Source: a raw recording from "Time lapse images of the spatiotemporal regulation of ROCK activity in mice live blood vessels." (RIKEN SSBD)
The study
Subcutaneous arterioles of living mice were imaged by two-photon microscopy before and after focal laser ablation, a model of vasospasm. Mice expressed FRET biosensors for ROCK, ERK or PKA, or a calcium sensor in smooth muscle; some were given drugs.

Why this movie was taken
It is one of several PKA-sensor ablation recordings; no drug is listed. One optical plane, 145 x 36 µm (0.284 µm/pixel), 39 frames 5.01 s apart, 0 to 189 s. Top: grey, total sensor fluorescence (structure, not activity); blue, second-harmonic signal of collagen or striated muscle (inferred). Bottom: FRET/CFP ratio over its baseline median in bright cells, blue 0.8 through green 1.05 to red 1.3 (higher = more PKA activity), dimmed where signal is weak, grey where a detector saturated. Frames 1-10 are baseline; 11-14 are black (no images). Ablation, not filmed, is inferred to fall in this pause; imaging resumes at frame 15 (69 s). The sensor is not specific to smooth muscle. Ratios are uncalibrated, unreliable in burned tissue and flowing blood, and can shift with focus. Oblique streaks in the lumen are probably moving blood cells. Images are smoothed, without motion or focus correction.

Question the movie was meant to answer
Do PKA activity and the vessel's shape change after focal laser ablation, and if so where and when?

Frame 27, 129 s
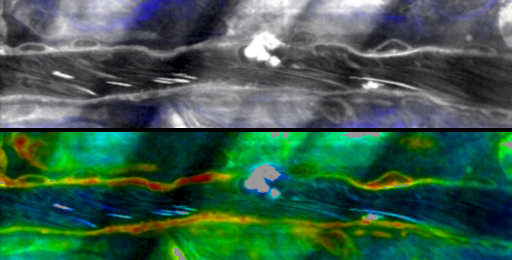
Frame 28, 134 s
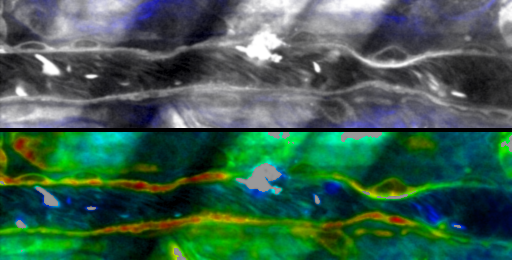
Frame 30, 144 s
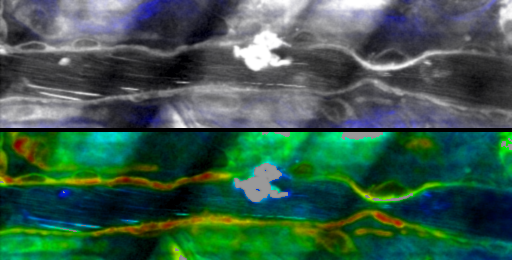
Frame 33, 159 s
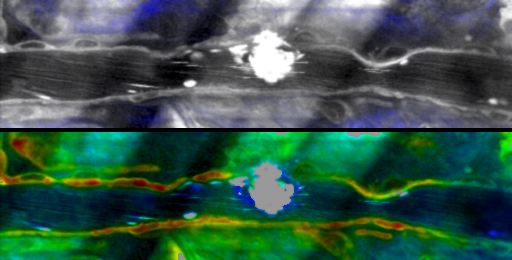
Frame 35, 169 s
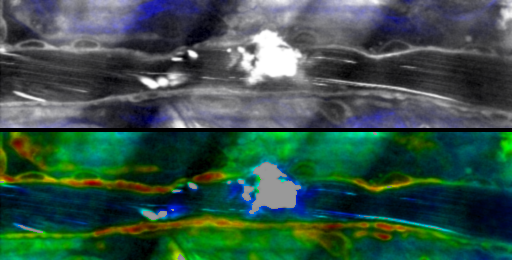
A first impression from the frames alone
In one wall segment, PKA is high before, low during and highest after its own re-contraction. Frames: the bulging cell and wall beneath it read high at 114-129 s, ease as the segment clamps (134-144 s), stay low while pinched (to about 159 s), then climb from 169 s. The lining beneath the cell reaches the highest ratio seen there at 179-189 s, with the lumen open. The whole-vessel spasm has a partly similar order: constricted by 70 s, then a PKA rise mainly at 90-115 s during reopening. Established: cAMP-PKA opposes RhoA-ROCK and lowers calcium. Inference: PKA may be inversely coupled to force in this cell, or may rebound after contraction and protect against another spasm. Against it: the opposite wall contracts while reading high, and the late rise follows the start of release.

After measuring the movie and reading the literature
PKA dip in one pinching cell: cause unresolved
In one wall cell of one mouse arteriole a PKA sensor appeared to dip and recover as that stretch re-tightened, but the cell also dimmed about threefold and blurred, showed no dip during the first spasm, and faced a wall that changed the opposite way, so the movie does not show that PKA runs inversely to contraction.

What could not be tested comes first. There is no z-stack, no raw channels, no dead sensor and only one re-contraction, so the cause of this dip cannot be proved. Smoothing, hue coding, clipping and a single optical plane could together have produced it.

After the inferred injury the arteriole clamps, reopens by about 110 s, then one short segment tightens again: width falls from about 45 to 22 px and returns to about 41 px by 174 s. In the bulging cell there, the displayed PKA ratio falls from 1.18 to 1.06 in the pinch, reaches 1.02 during reopening, and returns to its pre-injury 1.12, not above. The lining beneath barely dips, then climbs to 1.22, but saturated pixels vanish and its brightness falls by nearly half, so different pixels are compared.

Inverse coupling of PKA to force is not supported. In the first spasm the same cell shows no dip in 7 of 7 usable frames (16-22), long enough to cover a 15 s lag. What happened in the unfilmed pause is unknown. The facing wall steps up at the clamp, about 1.20 to 1.27. Reconstructed donor and acceptor signals fall together in the cell and rise together in the facing wall, not in opposite directions as a clean FRET change should.

I favour a plane change: the cell dims threefold, blurs, and new dots appear beside it. Evidence against this is substantial. Ratio follows brightness at zero lag (0.76 vs 0.34 for width), but follows width better if it trails by 10-15 s (0.85-0.88). Background correction and a slope estimate leave part of the dip. Blur persists after the ratio recovers. Two other cells dim by about a quarter without a comparable ratio fall. I therefore put this explanation at about 55%; a real lagged fall, injury and layer effects remain.

The late rise is probably part of a broader post-injury sensor rise, seen in 31 of 44 fixed wall segments over four movies, including only 3 of 11 in 200707_02. By eye, some segments in 200626_007 and 200707_04 stay narrow while reading high. Four of 33 companion segments show drops above 0.07; two accompany opening, one a saturated mass, one is unexplained. Protection against another spasm is untested.

The source paper was not found. The nearest opened paper, PMC4196583, shows vessel-wall FRET with diameter and marks focus-drift artefacts. What is left as new is a single unproven dip.

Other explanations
A. Real PKA fall in this cell trailing its contraction by 10-15 s, then recovery. For: lagged fit, residual after both corrections. Against: lag chosen after looking, single smooth event, 7 of 7 first-spasm frames without a dip, parallel donor/acceptor fall. About 17%.
B. Cell injury, shedding or sensor loss: dots resembling vesicles appear as the cell dims. Against: outline persists, ratio and some brightness return; dots may be another plane. About 15%.
C. Layer substitution or saturation alone: fits the lining (grey pixels 88-181 to 0), not the unsaturated rim. About 13%.
D. Protection against another spasm: untested; recording ends about 20 s after reopening.

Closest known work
PMC4196583 (opened, passages), nearest: intravital FRET of cGMP in mouse vessel walls with diameter, including subcutaneous vessels. Same: ratio imaging in a moving wall; marks focus-drift artefacts, treats antiparallel donor/acceptor changes as the sign of true FRET change, recommends dynamic masks. Differs: cGMP, drug-induced dilation, no ablation. Left over here: one cell's dip during a local re-contraction, which fails the antiparallel test and is not established.
PMC7383902 (opened, passages): review of FRET-biosensor mice, PKA as a brake on thrombus formation. Passages seen do not address wall contraction.
PMC3688948 (abstract only): PKA feedback on RhoA in gastric muscle.
PMC1315339 (abstract only): cAMP analogue tested on endothelin-constricted artery.
PMC4188025 (abstract only): calcium FRET sensor in arteriole muscle.

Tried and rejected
Claim that brightness explains the ratio better than width: holds only at zero lag; withdrawn after the lag test. Claim that the first spasm was fully in focus: edge width was 1.4-1.7 px, blurrier than baseline though mostly sharper than the pinch; softened. FRET-on-CFP slope: keeps the dip. Intensity alone: rejected as complete. Whole-field drop: rejected, tissue below 1.02-1.03 and upper wall to the right 1.02-1.07. 'None of the companions shows a dip': withdrawn, four drops listed. Donor/acceptor values are rebuilt from a smoothed, hue-coded display on an arbitrary ratio scale; only signs are used. Frame 15 cell values, lower wall at 27 and 34-35 in a check are contaminated; frames 16-19 use a 3 px offset.

